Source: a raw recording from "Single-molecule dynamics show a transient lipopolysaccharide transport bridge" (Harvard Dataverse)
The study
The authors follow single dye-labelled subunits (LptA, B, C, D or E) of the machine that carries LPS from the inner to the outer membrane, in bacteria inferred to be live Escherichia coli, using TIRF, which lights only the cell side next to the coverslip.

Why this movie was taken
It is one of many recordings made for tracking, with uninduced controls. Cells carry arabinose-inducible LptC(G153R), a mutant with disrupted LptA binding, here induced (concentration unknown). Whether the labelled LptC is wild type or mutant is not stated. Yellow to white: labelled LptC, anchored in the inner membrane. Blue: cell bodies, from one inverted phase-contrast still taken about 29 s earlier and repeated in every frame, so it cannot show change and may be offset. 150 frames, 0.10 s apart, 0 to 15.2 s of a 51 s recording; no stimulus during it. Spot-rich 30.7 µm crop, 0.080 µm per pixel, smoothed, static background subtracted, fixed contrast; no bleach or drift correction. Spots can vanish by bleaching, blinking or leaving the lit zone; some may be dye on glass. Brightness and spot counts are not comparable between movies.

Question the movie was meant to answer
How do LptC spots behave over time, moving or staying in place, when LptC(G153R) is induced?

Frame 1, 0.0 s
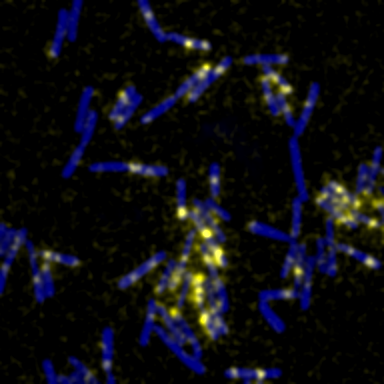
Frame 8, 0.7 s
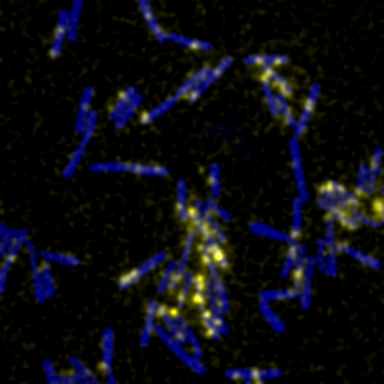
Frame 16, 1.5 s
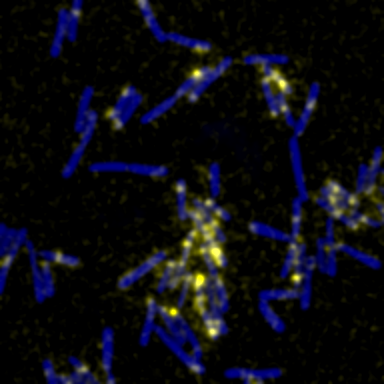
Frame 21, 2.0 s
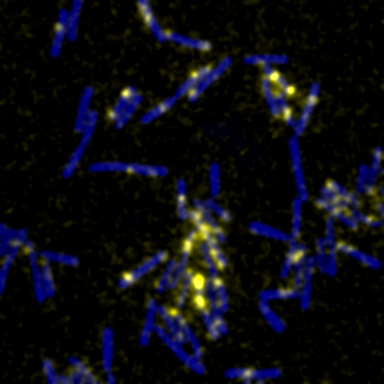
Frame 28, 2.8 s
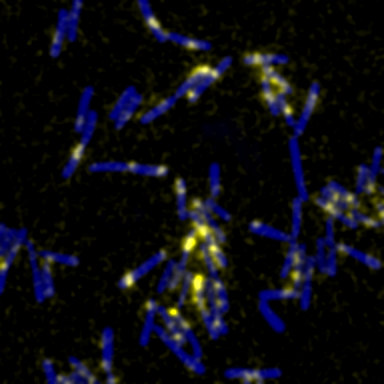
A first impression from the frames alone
LptC keeps returning to one cell end, a third long-lived site that the notes do not list. Seen: a bright focus sits at this cell end at about 0-1.7, 7.8-8.7, 10.4-11.7 and 13.0-15.2 s. Between these times it is dimmer or smeared. It uses two neighbouring positions roughly 0.4-0.5 µm apart, one at 0-1.7 and 10.4-11.7 s, the other at 7.8-8.7 and 13.0-15.2 s. The last stay spans every sheet frame from 13.0 to 14.7 s almost without displacement, except the dimmer 13.9 s, with a slight shift by 15.2 s. The summary names only two lasting sites and calls most LptC brief. Inference: LptC may be recaptured at a fixed partner such as LptA-LptD/E or an LptB2FG complex. Alternatively, polar curvature and several copies in one cell could keep refilling the same end. Unlike the edge spot, this site lies on a cell.

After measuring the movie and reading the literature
Bright LptC spot revisits one cell end
In one bacterium, a bright spot of an LPS-transport protein keeps reappearing near one cell end, but a simulation of slowly drifting copies can give similar returns, so a fixed docking site there is neither shown nor fully excluded.

First, what is missing. A docking site needs discrete positions, true arrest and a co-imaged partner. Discreteness was not tested, no LptD channel exists, and only 15 of 51 s were available. The episode test came out unable to separate free diffusion from a weak one-copy trap.

The returns are real, in one site of one cell. In the lower 0.6-1.6 µm of the oblique cell all 4 stated bright stays occur, plus one near 4 s. It is the only one of 965 in-cell points in this movie with 5 episodes, on for 65% of frames. Stage drift is about 0.04 µm.

Two preferred positions are suggested but not established. Automatically chosen stays pair up about 0.5-0.6 µm apart, yet the first stay wanders across both and often shows two blobs, and one linked track covers frames 94-150 through both. Crowding means that track may switch copies.

Arrest is mixed. Two of 4 stays spread with time, to 0.028 and 0.040 µm² at 0.5 s; two do not, and the one near 8 s (0.016) falls at the edge of what a strong trap gives. An isolated immobile spot gives 0.003-0.004, but jitter at the site is raised by blended neighbours, so part of the difference may be optical. Only 1 of 6 linked tracks there is still by the rule applied movie-wide. Sustained holding of many copies would give far longer stays (median 9.7 s simulated against 2.7 s seen).

Could ordinary motion do this? With copy number matched to the flicker, free copies give 4 or more episodes in 28-52% of ends, but 5 or more in only 7-22%, and a longest stay of 2.7 s in 5-40%. That is uncommon rather than impossible, and this site was picked as the best of many.

Places with 3 or more episodes appear in 5 of 5 other movies, including both uninduced controls. Five or more appear in 1 of 5 and in neither control, so the weaker pattern does not depend on LptC(G153R); the strong one is too rare to say.

Projection matters: TIRF shows a thin layer, neighbouring cells overlap, both ends of this cell are brighter than its middle, and clipping hides copy number. The fixed sheet frames also hid the stay near 4 s and the spot's sideways shift in frames 118-126.

The nearest opened paper, PMC4768149, shows a bridged pump arrested and an unbridged one mobile. PMC11898776 reports no new LPS at old poles. What is new is one described example. The source paper could not be opened.

Verdict: recurrence confirmed; fixed docking not supported. Slow diffusion of several copies, about 70%, is inferred, not shown.

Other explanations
1. Recapture at a fixed partner (LptA-LptD/E or LptB2FG): about 12%. For: the stay near 8 s is flat in two analyses (0.012 to 0.008; 0.017 to 0.016); stays pair up at two positions; 2 of 4 stays show no growth. A weak one-copy trap fits the on-time slightly better than free diffusion (53% against 40%) and is otherwise indistinguishable. Against: the last stay spreads, only 1 of 6 tracks is still, one track links the positions. New LPS is not seen at old E. coli poles although LptD is there (PMC11898776); weak, as this site is subpolar.
2. Confinement in a domain about 0.5-1 µm wide, or a temporary cluster: about 12%. Not tested. Comparable confinement is reported for TonB (PMC5147803).
3. Geometry (ends flatter on the glass, neighbour overlap) as main cause: about 6%. For: on-time is high at both ends and low in the middle (0.61-0.66 against 0.15). Against: bursts are separate moving spots.
4. Dye on glass: below 1%; the focus moves more than the immobile spot.

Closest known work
Nearest opened: PMC4768149 (passages): AcrB, an inner-membrane pump, is stationary (D about 7e-4 µm²/s) when linked to outer-membrane TolC and mobile (0.035 µm²/s) without it. Same kind of TIRF test of bridge-dependent arrest; different machine, and no returns to one place in the passages read.
PMC11898776 (opened passages): new E. coli LPS goes in along the cylinder and septum, not at old poles, while LptD-Halo is all round. Same pathway; bulk LPS and LptD, not LptC spots.
PMC5147803 (opened passages): TonB confined within 0.27 µm radius, with simulation of curvature and exposure blur.
PMC4276291 (opened passages): mobile foci of a simple membrane protein, no localisation bias around the cell.
PMC10842706 (source paper): not openable; PMC11898776 cites it for single-molecule detection of Lpt bridges.
PMC10794137, PMC13742822 and PMC12738788 were opened by keyword and gave nothing relevant.
Left as new: only this one described example of LptC revisits at a cell end.

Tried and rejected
First detector placed many points on saturated plateaus; refitted with saturated pixels masked.
First simulations flickered more than the data (CV 0.74-1.45 against 0.53) and were replaced by 60-100 copies plus noise. Too few copies made repeated episodes look easier (4 or more in 34-84%).
A weak one-copy trap gave nearly the same counts as free diffusion, so episode counts cannot decide. Motion within stays separates the immobile spot and a strong multi-copy trap, but splits 2 of 4 on the real stays.
Spot (199,278) was dropped as a second immobile control because it blends with neighbours.
Still tracks per 100 µm² of cell are higher in 2 uninduced (14.7, 16.9) than in 4 induced movies (6.3-12.9); not interpreted, since contrast and crowding differ.
Not run or not possible: a test for two discrete positions, a joint probability, the remaining 36 s, LptD co-imaging.

